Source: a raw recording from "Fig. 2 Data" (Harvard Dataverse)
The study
The project concerns the maturation time of fluorescent proteins in living cells. In this experiment (2014-02-16), bacteria (E. coli, inferred) were kept in linear tracks of an agarose microfluidic chip. Three strains shared the chip: mut1 and mut2 (inferred GFPmut1 and GFPmut2) and MG (inferred MG1655 parent without GFP).

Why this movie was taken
It is one of 20 track crops from 5 fields, here MG, track 1 of field 1, inferred to be an autofluorescence control. The track is 100 µm long and 1.2 µm deep, with flow gutters at its ends (layout inferred). Medium is M9-based; logged temperature 34.5 (°C inferred); 40x objective. Top panel: phase contrast, cells dark. Bottom: GFP channel, same place and time, brighter meaning more signal, autofluorescence included. There are 330 frames, 3 min apart (unit inferred), 0 to 987 min; 0.099 µm per pixel. No stimulus or medium switch is recorded. Fluorescence was smoothed and each frame's background median subtracted; uneven glow can remain. Contrast is fixed across all movies; bleaching is not corrected. Loose cells outside the track may be another strain.

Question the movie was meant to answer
How do the cells in the track behave over time, and what signal, if any, do cells inferred to lack GFP give in the GFP channel?

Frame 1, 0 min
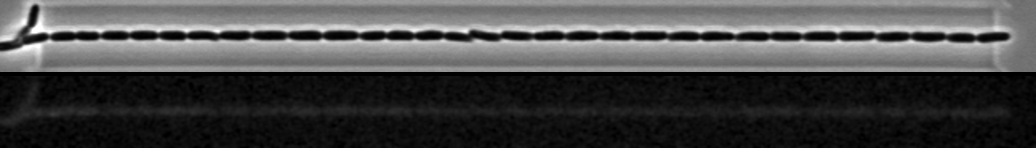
The system is a single file of E. coli, inferred to be the MG1655 parent without GFP, growing in a narrow agarose track. Nutrients and wastes should diffuse through the gel and along the gutters. Each rod elongates by inserting new wall along its sides, then builds a septum at midcell. Because the track holds only one row, growth anywhere must push neighbours toward the open ends, where flow can carry surplus cells away. The movie tests whether that turnover stays steady for hours, and how much light the cells give in the GFP channel without the reporter. In E. coli such light comes largely from flavins, and it sets the baseline to subtract from GFP-bearing strains.

The track is already full: about 30 rods, mostly near 3 µm long, lie pole to pole from one gutter to the other. Pinched junctions separate them, though a still frame cannot distinguish a closing septum from two touching cells. Near the middle, two poles have slipped past each other, probably because the crowded file is under compression. At one mouth, rods lie at an angle in the gutter; they could be expelled kin or another strain. The file gives only a faint, fairly even glow barely above background, consistent with autofluorescence and with no strongly GFP-expressing cell in the row.

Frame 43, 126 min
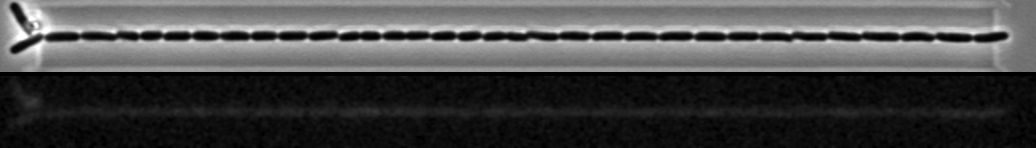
The file is behaving as a steady conveyor: growth and division keep refilling the track while surplus cells leave at both mouths. Rods move apart from a point that stays near the middle, so each half feeds its own exit, and the whole row doubles in about 30 min. At 21 min a rod projects from one mouth into the gutter; by 42 min it has gone, presumably swept off by flow. The opposite gutter holds a new arrangement of rods each time, some apparently tilted, so many are probably expelled kin.

Cell length rises and falls together along the row: rods are longer and fewer at 42 and 105 min, then shorter and more numerous at 84 and 126 min. Partly synchronous division among close relatives could explain this.

At 84 min a gap opens behind the two outermost cells near the crowded mouth, and by 87 min both have left. Cells at the ends can therefore slide free of the row, perhaps drawn by flow, and are not only pushed out. The GFP-channel signal stays faint despite this turnover, as expected if daughters renew only native fluorophores such as flavins.

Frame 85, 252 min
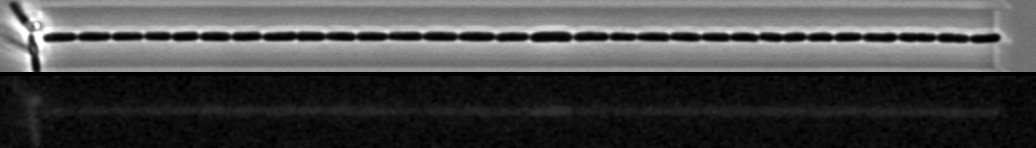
The system loses one of its two exits: no rod leaves the clear mouth after about 153 min, so nearly all growth now drives the file toward the crowded mouth. At the clear mouth the terminal rod's outer pole stays fixed through 252 min, and the point from which rods move apart lies within a few µm of it, no longer near midtrack. What holds that rod is not visible. The rods just inside it grow slowly, doubling in about 43 min against 32–34 min for the whole file, and their GFP-channel signal is about a quarter higher, as expected if slower growth dilutes native fluorophores less. In dead-end channels, friction likewise slows growth (PMC5938360). At the crowded mouth, rods protrude across gutter cells and leave throughout.

One lineage begins to differ. A rod still undivided when its neighbours have split by 210 min reaches about 6 µm and divides by 225 min. One daughter widens visibly from about 234–240 min while elongating only from 3.3 to 4.4 µm between 228 and 252 min, a doubling time near 58 min. By 252 min it is a single swollen cell, and its extra thickness could explain most of its slightly higher GFP-channel signal. Its sister grows faster and divides by 240 min.

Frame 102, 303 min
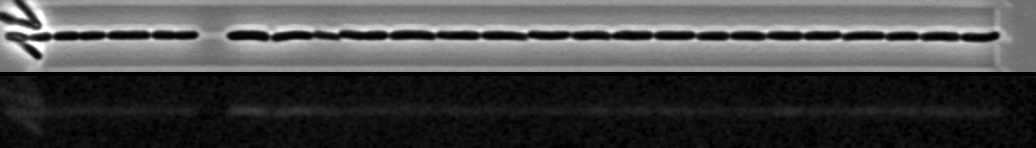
The thick cell and its closest kin stop growing and become a plug. The thick cell holds near 4.5 µm from about 258 min; the two daughters of its sister follow, the bent neighbour near 4.4 µm from 267 min and the short rod near 2.5 µm. All three descend from the rod that divided late at 225 min, so inherited damage fits better than a local shortage, and rods on both sides keep growing and divide by 270 min.

Growth on the inner side carries the group about 30 µm toward the crowded mouth until the thick cell jams at about 291 min. Two rods leave the clear mouth at 270–279 min, and from about 288 min inner growth turns that way, reversing the earlier one-way traffic. Rods outside the plug continue outward as intact cells, so a gap opens, 1.8 µm at 300 min and 2.9 µm at 303 min. Flow or drag at the mouth probably draws them; no rod is seen to lyse.

The thick cell's GFP-channel signal is nearly twice that of the row until 267 min. It then falls, with the bent neighbour's, to less than half the row's by 279 min, and recovers by 288 min with no change in outline. Leakage would not reverse so fast. Flavins such as FAD fluoresce when oxidised and not when reduced (PMC6092379), so a brief redox shift is one guess.

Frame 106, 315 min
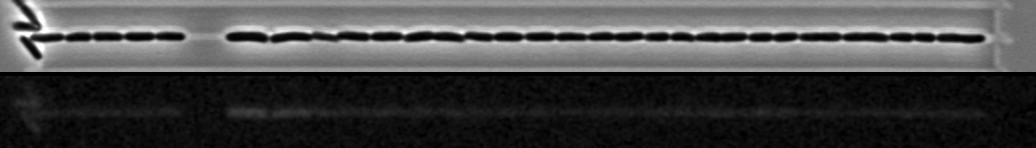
The thick, apparently arrested cell has become a plug that splits the row into two independently growing files. It, its bent neighbour and the short rod beyond neither lengthen nor move appreciably, so they are no longer passive cargo; the thick cell is probably wedged against the agarose walls. The two rods just behind the plug lengthen by nearly a third in 12 min, a doubling time near 30 min, and one divides by 312 min. Growth this close by argues for arrest within those cells rather than local starvation. With the plug immobile, inner growth keeps pushing rods toward the opposite mouth, where surplus cells disappear.

Outside the plug, rods also grow and divide, yet the gap widens from about 2.9 to 4.1 µm. Its outer edge shifts mainly when the outermost rod is lost, at 303–306 and 309–312 min, supporting outward sliding, possibly drawn by flow. GFP-channel signal in the thick and bent cells is now two to three times that of growing rods, more than the extra thickness can explain; elsewhere in the row it stays at baseline.

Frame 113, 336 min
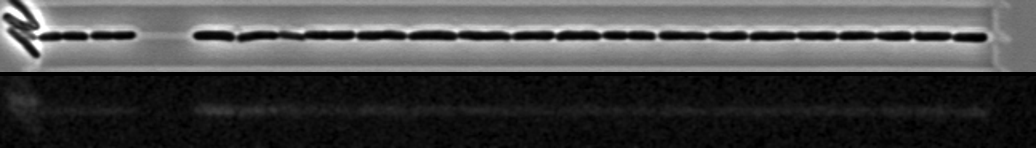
The plug is arrested but not permanently wedged, which corrects my last note: it sticks and slips. It barely moves until 318 min, slides about 3 µm outward by 324 min, then holds again. The inner row probably pushes it until friction yields. During the main slip, the outer rods move outward by a similar distance across the open gap, probably through displaced fluid or shared flow rather than direct contact. The gap then reaches about 5.6 µm as outer rods keep leaving.

The three plug cells do not elongate, while the rod just behind them lengthens by about 60% in 21 min, again close to a 30 min doubling time. Across the inner file, rods go from about 2.8 to 4.3 µm and fall from roughly 22 to 15, so elongation and loss outpace division, which supports partial synchrony. At the crowded mouth, a departing rod probably pivots among the tilted cells by 336 min, as expected if they include kin. GFP-channel signal in the thick and bent cells stays roughly two to three times that of growing rods.

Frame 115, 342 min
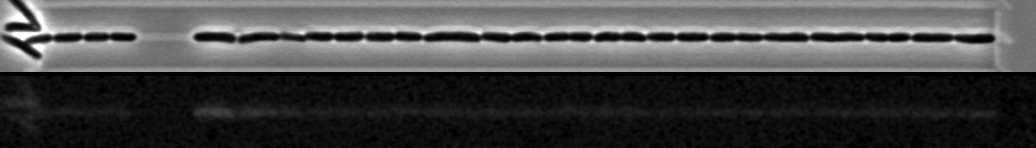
The inner file has entered a burst of division. Beside the plug, rods of about 5 µm split into daughters near 2.6 µm, beginning with the nearest by 339 min. By 342 min several more have separated or are deeply notched, taking the count from 15 to roughly 18 even though about two rods leave at the clear mouth. This supports partial synchrony among probable relatives, though an undivided 5.4 µm rod between freshly divided pairs shows it is loose.

The plug is in a stick phase: its three cells neither lengthen nor move, so inner growth again drives rods toward the clear mouth.

Outside it, the innermost rod resolves into two daughters, yet the gap holds near 5.5 µm. The outermost rod advances about 1.2 µm against a tilted gutter cell, roughly what growth of this short file predicts, so flow need not be pulling it now. GFP-channel signal in the thick cell is higher by 342 min, about three times that of growing rods, and in its bent neighbour it stays near twice.

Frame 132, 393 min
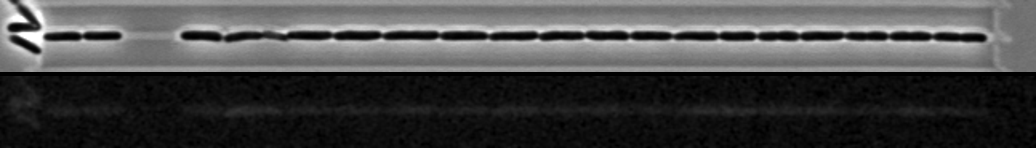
The thick plug cell loses its extra GFP-channel signal again while the cell itself looks intact. The signal, about three times that of growing rods at 351 min, drops between 351 and 360 min and then stays at or below theirs, while its bent neighbour stays near twice. The thick cell keeps its length near 4 µm and its dark body, so thickness does not set its glow. So abrupt a loss in one cell does not fit gradual bleaching. A failing membrane could have leaked small fluorophores, but this cell already dimmed and recovered once, at 273–288 min, so a reversible redox change is at least as likely and the loss does not show death.

The inner file completes another division cycle: rods reach about 4.5 µm by 366 min, split to near 3 µm by 375 min, taking the count from about 15 to 22, and lengthen back to about 4.2 µm by 393 min as others leave. This burst comes roughly 30 min after the last, strengthening partial synchrony.

The plug slips outward about 0.9 µm between 375 and 384 min. The outer rods shift similarly, keeping the gap near 5.7 µm, again suggesting coupling through trapped fluid.

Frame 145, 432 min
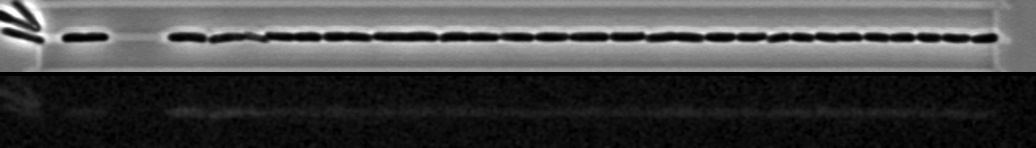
The thick plug cell brightens again: its GFP-channel signal returns above baseline at about 402 min, to nearly twice that of growing rods, and stays up. Leaked contents would be hard to replace without metabolism, so this second dimming and recovery fits a reversible change better, perhaps in flavin redox state. The cell still does not elongate, so it remains arrested.

The plug slips outward about 1.3 µm between 405 and 414 min, but the outer rods' inner end stays put and the gap narrows from about 6.6 to 5.3 µm. This weakens my idea of coupling through trapped fluid. Outer growth is unaffected: after the outermost rod leaves by 405 min, the remaining pair lengthens about 55% in 21 min. Another loss by 432 min leaves one long rod.

The inner file divides again by 405 min, rising from about 15 to 22 rods. By 432 min short rods have reappeared toward the clear mouth while plug-side rods are still long and notched, so synchrony is loosening. At 420 min the last rod separates from the row into the gutter, supporting removal by flow.

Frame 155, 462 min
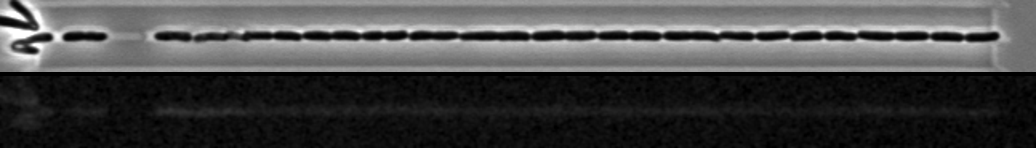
The outer file has regenerated itself from one cell. The lone rod left at 432 min divides by 438 min, and the pair grows from about 4.3 to 7.1 µm by 456 min, a doubling time near 33 min, so a plug of arrested cells next door does not slow it. The pair's inner pole stays put, so all its growth is directed outward; its outer pole reaches a tilted gutter cell by 447 min. By 462 min the outer daughter has probably slid into the mouth, about 1 µm clear of its sister. Growth alone cannot open that space, so flow or drag from gutter cells probably helps.

The plug creeps outward about 1.3 µm, narrowing the gap to about 4.4 µm while the outer rods stay anchored, further evidence against fluid coupling. The thick cell now starts to deteriorate: it still does not elongate, and from about 450 min its evenly dark body turns patchy and paler. Its bent neighbour is already paler and broken. GFP-channel signal in both stays about twice that of growing rods, so the loss of density is not matched by loss of native fluorophores.

Inner rods lengthen until about 447 min, then divide patchily, consistent with loosening synchrony.

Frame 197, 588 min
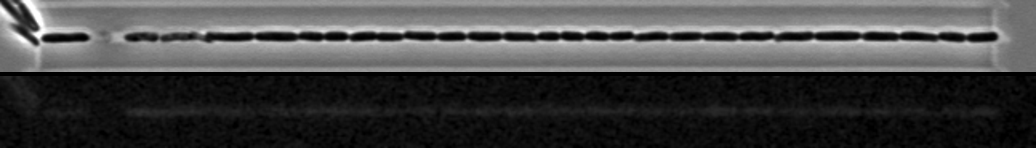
The plug is still arrested, and the thick cell keeps deteriorating. The patchy paling that began near 450 min deepens, its body looks thinner than growing rods from about 504 min, like its bent neighbour, and it does not elongate. GFP-channel signal drifts down, to less than twice that of growing rods in the thick cell and close to theirs in the bent one. Some native fluorophores remain, but this cannot show whether the cells are alive.

The plug creeps outward about 3 µm, probably pushed by inner growth. The outer file's inner pole now retreats about 1.7 µm, as the gap narrows to roughly 3.5 µm. A small dense speck in the gap moves outward too. It was absent when the gap formed and became visible only after the thick cell turned patchy, so it may be material shed by the plug; such debris could transmit some force.

The outer file keeps renewing itself from its inner rod: one rod gives a pair, then outer daughters leave, sometimes across a small gap. Inner rods now divide in local patches, with long rods beside the plug and short ones farther along at 546 min. At the clear mouth, departing rods bend to the same side at 483 and 546 min, supporting removal by directional flow.

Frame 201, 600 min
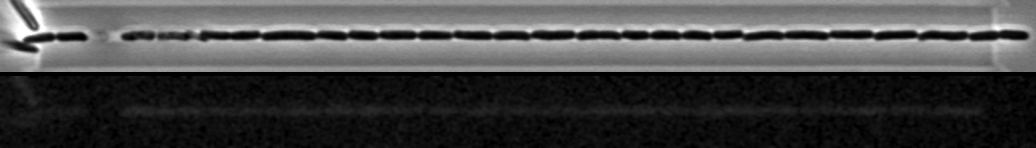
Growth inside the track now drives expulsion at both ends. At the crowded mouth, the lone outer rod elongates from about 4.6 to 6.1 µm in 12 min, a doubling time near 30 min. It constricts by 597 min and resolves into two daughters by 600 min. Its inner pole and the gap barely shift, so the 1.7 µm advance fits growth alone. The outer daughter meets the tilted gutter cell and probably levers it round toward the track axis as it slides past.

In the inner file, the stretch from the plug to one recognizable outer rod lengthens by about a quarter. That implies a doubling time near 36 min and carries this rod about 16 µm outward. Four rods ahead of it leave by 597 min. It then divides, leaving one daughter protruding into the gutter. Of about 20 rods tracked, it is the only one clearly divided, though the plug-side rod is notched; this is mainly an elongation phase.

The arrested plug creeps only about 0.3 µm, and its GFP-channel signal stays slightly raised.

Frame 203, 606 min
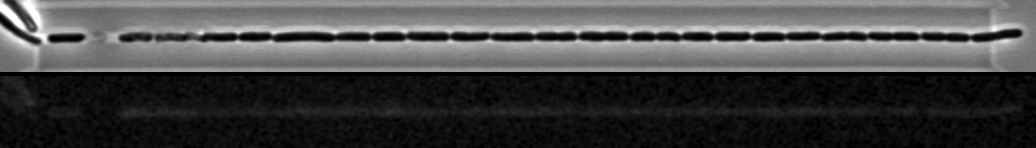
The system keeps shedding cells at both mouths while a new round of division starts in the inner file. Displacement there rises steadily with distance from the plug: between 600 and 603 min, rods near it shift about 1 µm outward and those near the clear mouth about 5 µm. Growth is therefore spread along the whole file, with a doubling time near 30 min. Both daughters at that mouth leave by 603 min. The next rod bends into the gutter and is replaced by 606 min by another bent the same way, supporting directional flow.

The notched plug-side rod resolves into two daughters, as does a rod near the clear mouth whose neighbours are notched. The long third rod reaches about 5.8 µm undivided, so synchrony remains loose.

At the crowded mouth, the outer daughter leaves between 603 and 606 min and a long curved rod occupies the gutter, possibly the tilted cell swung round or a newcomer. The remaining sister can refound the outer file. The plug and its slightly raised GFP-channel signal barely change.

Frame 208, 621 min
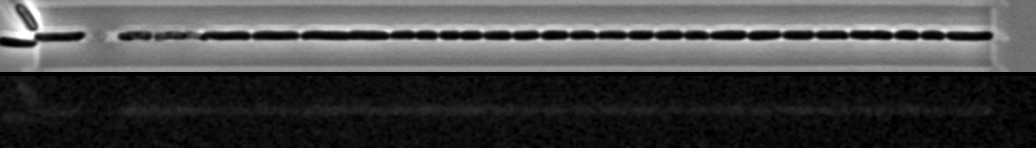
Growth and division come apart in one inner cell. The third rod from the plug lengthens from about 5.7 to 8.4 µm without visibly separating, showing at most a shallow constriction. It grows as fast as its neighbours, so its wall synthesis is normal and only its septation seems late; a brief division block, perhaps from DNA damage, is one guess. Several rods just beyond it divide on schedule, mostly at 612–621 min, while the two beside the plug only elongate. The file doubles in about 32 min, so roughly eight rods leave the clear mouth and the count stays near 22.

At the crowded mouth, the curved gutter cell constricts and splits by 612 min, so it is alive and growing; its outer daughter is gone by 615 min. The lone track rod grows outward from about 3.5 to 4.8 µm with its inner pole fixed. After it meets the remaining daughter, that cell swings toward the track axis, supporting levering, though flow may help.

The plug, gap and slightly raised GFP-channel signal hold steady.

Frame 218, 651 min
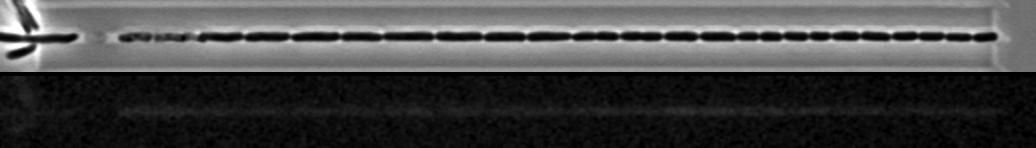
The long inner cell recovers its division programme, so its block was only temporary. Around 8.4 µm at 621 min, it splits near the middle by 627 min into daughters of roughly 5 µm. The plug-side daughter appears to divide again by 636 min, and its sister, notched at 642 min, by 645 min. Several cell equivalents had therefore been growing without a completed septum, and this rapid catch-up argues against lasting damage; the cause of the delay remains unknown. Between 645 and 651 min, this region still grows with a doubling time near 33 min. A rod protruding from the clear mouth at 630 min is gone by 636 min.

At the crowded mouth, the growing track rod slides past the gutter cell, which seems to divide by 642 min, leaving a short daughter tilted aside. The track rod's inner pole then jumps outward about 0.7 µm, probably as resistance yields, and partly returns by 651 min. The arrested plug stays put, with its signal slightly raised.

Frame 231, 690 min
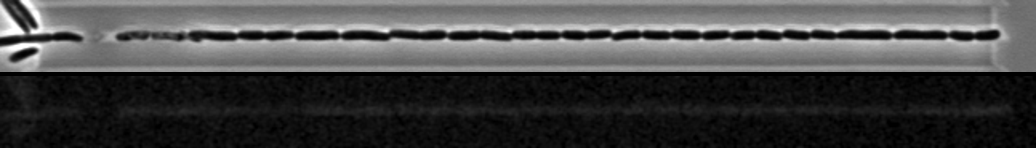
The inner file passes through another growth and division cycle, with the delayed cells now back among their neighbours. The two rods beside the plug lengthen from about 4.5 to 5.3 µm by 663 min and have both divided by 672 min, after several rods just beyond them had split. The plug-side daughter pair then lengthens by about half in 18 min, a doubling time near 31 min. By 678 min most rods are near 4 µm. Division then raises the count from about 19 to 24 by 690 min, though two 5 µm rods near the clear mouth remain undivided, so synchrony is still loose.

At the crowded mouth, the track rod's inner pole shifts inward about 0.5 µm by 663 min, then holds. A constriction appears by 690 min, marking off an inner daughter near 3 µm that could refound the outer file. The short gutter cell lengthens and swings beside it by 672 min; a shorter cell is there at 684 min, either its daughter or a replacement.

The plug stays arrested and patchily pale, its GFP-channel signal now barely distinguishable from growing rods.

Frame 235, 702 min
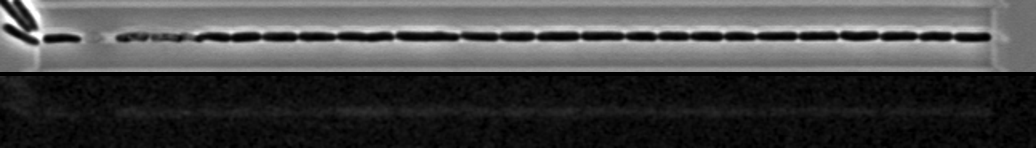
The outer file again renews itself from its inner daughter. The constricted track rod separates by 693 min; its outer daughter pivots and is gone by 696 min. The remaining rod then moves about 0.5 µm outward, perhaps following its sister, and grows from about 3.0 to 3.6 µm between 693 and 702 min. Its outer pole now stays put while the inner pole extends back toward the plug, so growth here is not always directed outward.

The short gutter cell lengthens from about 3 to nearly 4 µm and swings across the vacated mouth without touching the track rod. Flow or its gutter neighbours therefore probably turn it, and levering is not always needed.

The inner file mainly elongates, with a doubling time near 30 min, expelling about six rods and dropping to about 20. The plug-side rod divides by 699 min, and one late rod appears to split at the clear mouth, while another near the plug reaches 6 µm undivided. The plug and faint GFP-channel signal hold steady.

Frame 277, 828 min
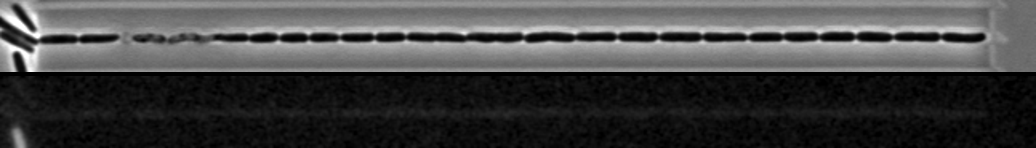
A growing outer file is now pushing the arrested plug backward. Its inner pole advances about 3.6 µm toward the plug, and from 765 min the plug, which had crept outward, retreats about 1.5 µm toward the inner file. The gap shrinks from about 3.5 to 1.4 µm, so debris or trapped fluid probably transmits the force, while tilted gutter cells resist outward growth. The plug cells look increasingly fragmented, and their GFP-channel signal no longer clearly stands out, consistent with advancing deterioration.

The inner file keeps growing. Undivided rods near 6.6, 9 and 10 µm lie progressively nearer the clear mouth from 765 to 807 min; this may be one lineage with delayed septation, and the longest protrudes from that mouth at 813 min and is gone by 816 min. Expelled rods turn to the same side there, supporting directional flow.

In the crowded gutter, a rod glowing far above baseline comes into view at 735–762 min and one does so again from 807 min. Each is probably from a GFP strain. Tilted neighbours stay dim, supporting their identity as GFP-free, probably expelled kin.

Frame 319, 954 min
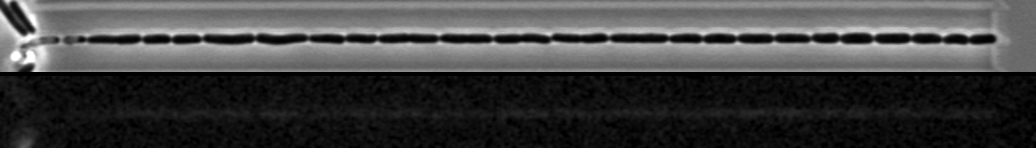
The inner file is finally expelling the arrested plug. The plug holds until about 930 min and creeps less than 1 µm by 948 min. It then gives way, moving about 3 µm by 951 min and a further 7 µm or so by 954 min, when it protrudes into the crowded gutter as thin, pale remains with dark growing rods close behind. As it yields, the point from which inner rods move apart shifts from just behind the plug to the clear mouth, so almost the whole file's growth drives the last step. At a doubling time near 30 min that growth supplies about 7 µm in 3 min, enough without an outside pull. Both outer rods have gone and the gutter cells facing the mouth clear by then; whether they released the file, flow removed them, or the plug pushed them out is unresolved.

Until then the outer file keeps renewing itself, with two or three rods and a gap near 1.2 µm, so its backward push on the plug did not continue.

Inner rods near 4 µm divide between 849 and 870 min, raising the count from about 18 to 22. At the clear mouth, protruding rods again bend to one side. GFP-channel signal along the row stays at baseline, and the remains do not stand out.

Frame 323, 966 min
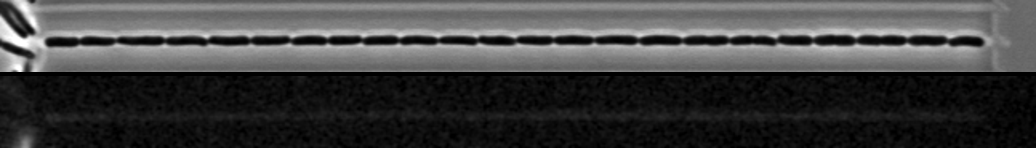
The last remains of the plug are gone by 957 min, so the track is one growing row again and its main direction of expulsion has reversed. Until 963 min, the rods nearest the clear mouth barely move. Displacement instead increases toward the crowded mouth, reaching about 6 µm in 3 min. The row extends roughly 7% in each of the first two steps, a doubling time near 30–33 min, so growth alone explains this shift. About five rods leave there by 966 min, one sliding along a tilted gutter cell that stays put, so that cell does not block the exit.

By 966 min the terminal rod at the clear mouth has also left. The stationary point now lies about 20 µm inside that end, probably where resistance to the two exits balances.

Several rods near 6 µm divide, keeping the count near 22–23 despite losses, so cells that grew behind the plug show no lasting impairment. GFP-channel signal in the row stays at baseline; a bright spot in the crowded gutter is probably a GFP-strain cell.

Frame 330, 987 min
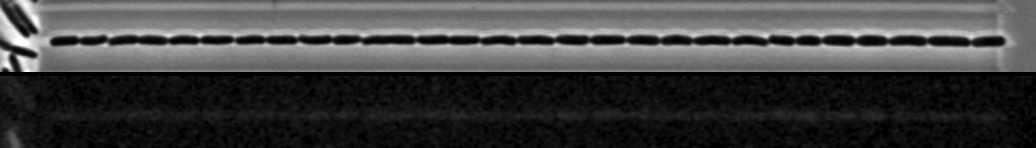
The row ends the movie as one growing, dividing file that still empties mainly at the crowded mouth. About ten rods leave there in 21 min, three pairs of them newly divided or nearly so, against two at the clear mouth. The balance point between exits wanders: it lies within about 5 µm of the clear mouth at 969–972 min, while the terminal rod there barely advances, and about 30 µm inside once that rod has gone. Resistance at each exit therefore probably changes as rods leave.

Growth stays near a 33–35 min doubling time. Division runs as a loose wave, first toward the clear mouth, then by 981–987 min among rods near 5 µm in the other half. The count rises from 23 to about 28, with one long rod still undivided.

GFP-channel signal along the row remains at baseline after nearly 30 doubling times, as expected for native autofluorescence. The brighter gutter signal coincides with a rod near the tilted cell, probably from a GFP strain.

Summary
E. coli in this track form a self-renewing single file: rods elongate along its length, divide, and push surplus cells out of the ends, where flow probably sweeps them away. The row is full at 0 min and remains a growing file to 987 min, with doubling times mostly near 30–36 min.

At first the file empties at both mouths. From about 153 min the clear mouth stops releasing rods, and nearly all growth drives cells toward the crowded mouth until about 270 min. Three cells of one lineage, traced to a rod that divided late at 225 min, stopped elongating by about 258–267 min and jammed at about 291 min. The inner file then emptied toward the clear mouth, and a gap opened outside the plug at 300–303 min, leaving two growing files. The inner file divided in loosely synchronous bursts near 342, 375 and 405 min; the outer one repeatedly regrew from one or two rods. The plug slipped and stuck, became patchily pale from about 450 min, and was pushed slightly back around 765–828 min. It gave way at 948–957 min, probably driven by inner growth once resistance fell. The reunited row then emptied mainly through the crowded mouth.

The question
The movie answers the behavioural part clearly: the cells grow, divide and are expelled throughout, except for the arrested group (0, 336, 588, 690 and 987 min). It answers the signal part well in relative terms. Growing rods give a faint, fairly even GFP-channel glow of roughly 3.5–5.5 counts above background, similar at 0 and 987 min. Two other tracks labelled MG give mostly 3–6 counts, whereas one track each labelled mut1 and mut2 averages about 13–28 and 27–56 counts. This fits native autofluorescence, probably largely flavins, but the strain identity is inferred, and background subtraction and uncorrected bleaching prevent an absolute value. The arrested cells are an exception, at two to three times the growing rods (303–351 min), still far below the GFP tracks. Much brighter gutter rods, first at 735–762 min and again from 807 min, are probably another strain.

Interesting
1. The arrested thick cell's glow is reversible. It falls below that of growing rods by 279 min, together with its bent neighbour's, recovers by 288 min, falls again alone by 360 min and returns by 402 min. Stressed E. coli can raise flavin autofluorescence, and FAD fluoresces only when oxidised (PMC6092379), so undiluted or extra flavins plus redox shifts could explain this. Arrest and shared descent are fairly certain; the chemistry and time of death are not. Viability and membrane-potential dyes with spectral imaging would test it.

2. One rod reached about 8.4 µm at 621 min while growing normally, split by 627 min, and its daughters divided again by 645 min. A temporary septation block is likely, its cause unknown; another rod neared 10 µm before leaving at 813–816 min. Labelled FtsZ and an SOS reporter could separate late ring assembly from DNA damage.

3. The direction of expulsion switched repeatedly: both mouths, then the crowded one (about 153–270 min), then the clear one for the inner file (from about 288 min), then mainly the crowded one as the plug gave way (945–954 min). While the clear exit was blocked, rods beside it doubled in about 43 min and glowed about a quarter more. Shifting friction or exit resistance probably sets the direction; the switches are clear, the mechanism uncertain. Varying gutter flow and clearing one mouth, with single-cell tracking, would test it and show whether position affects which lineages persist.

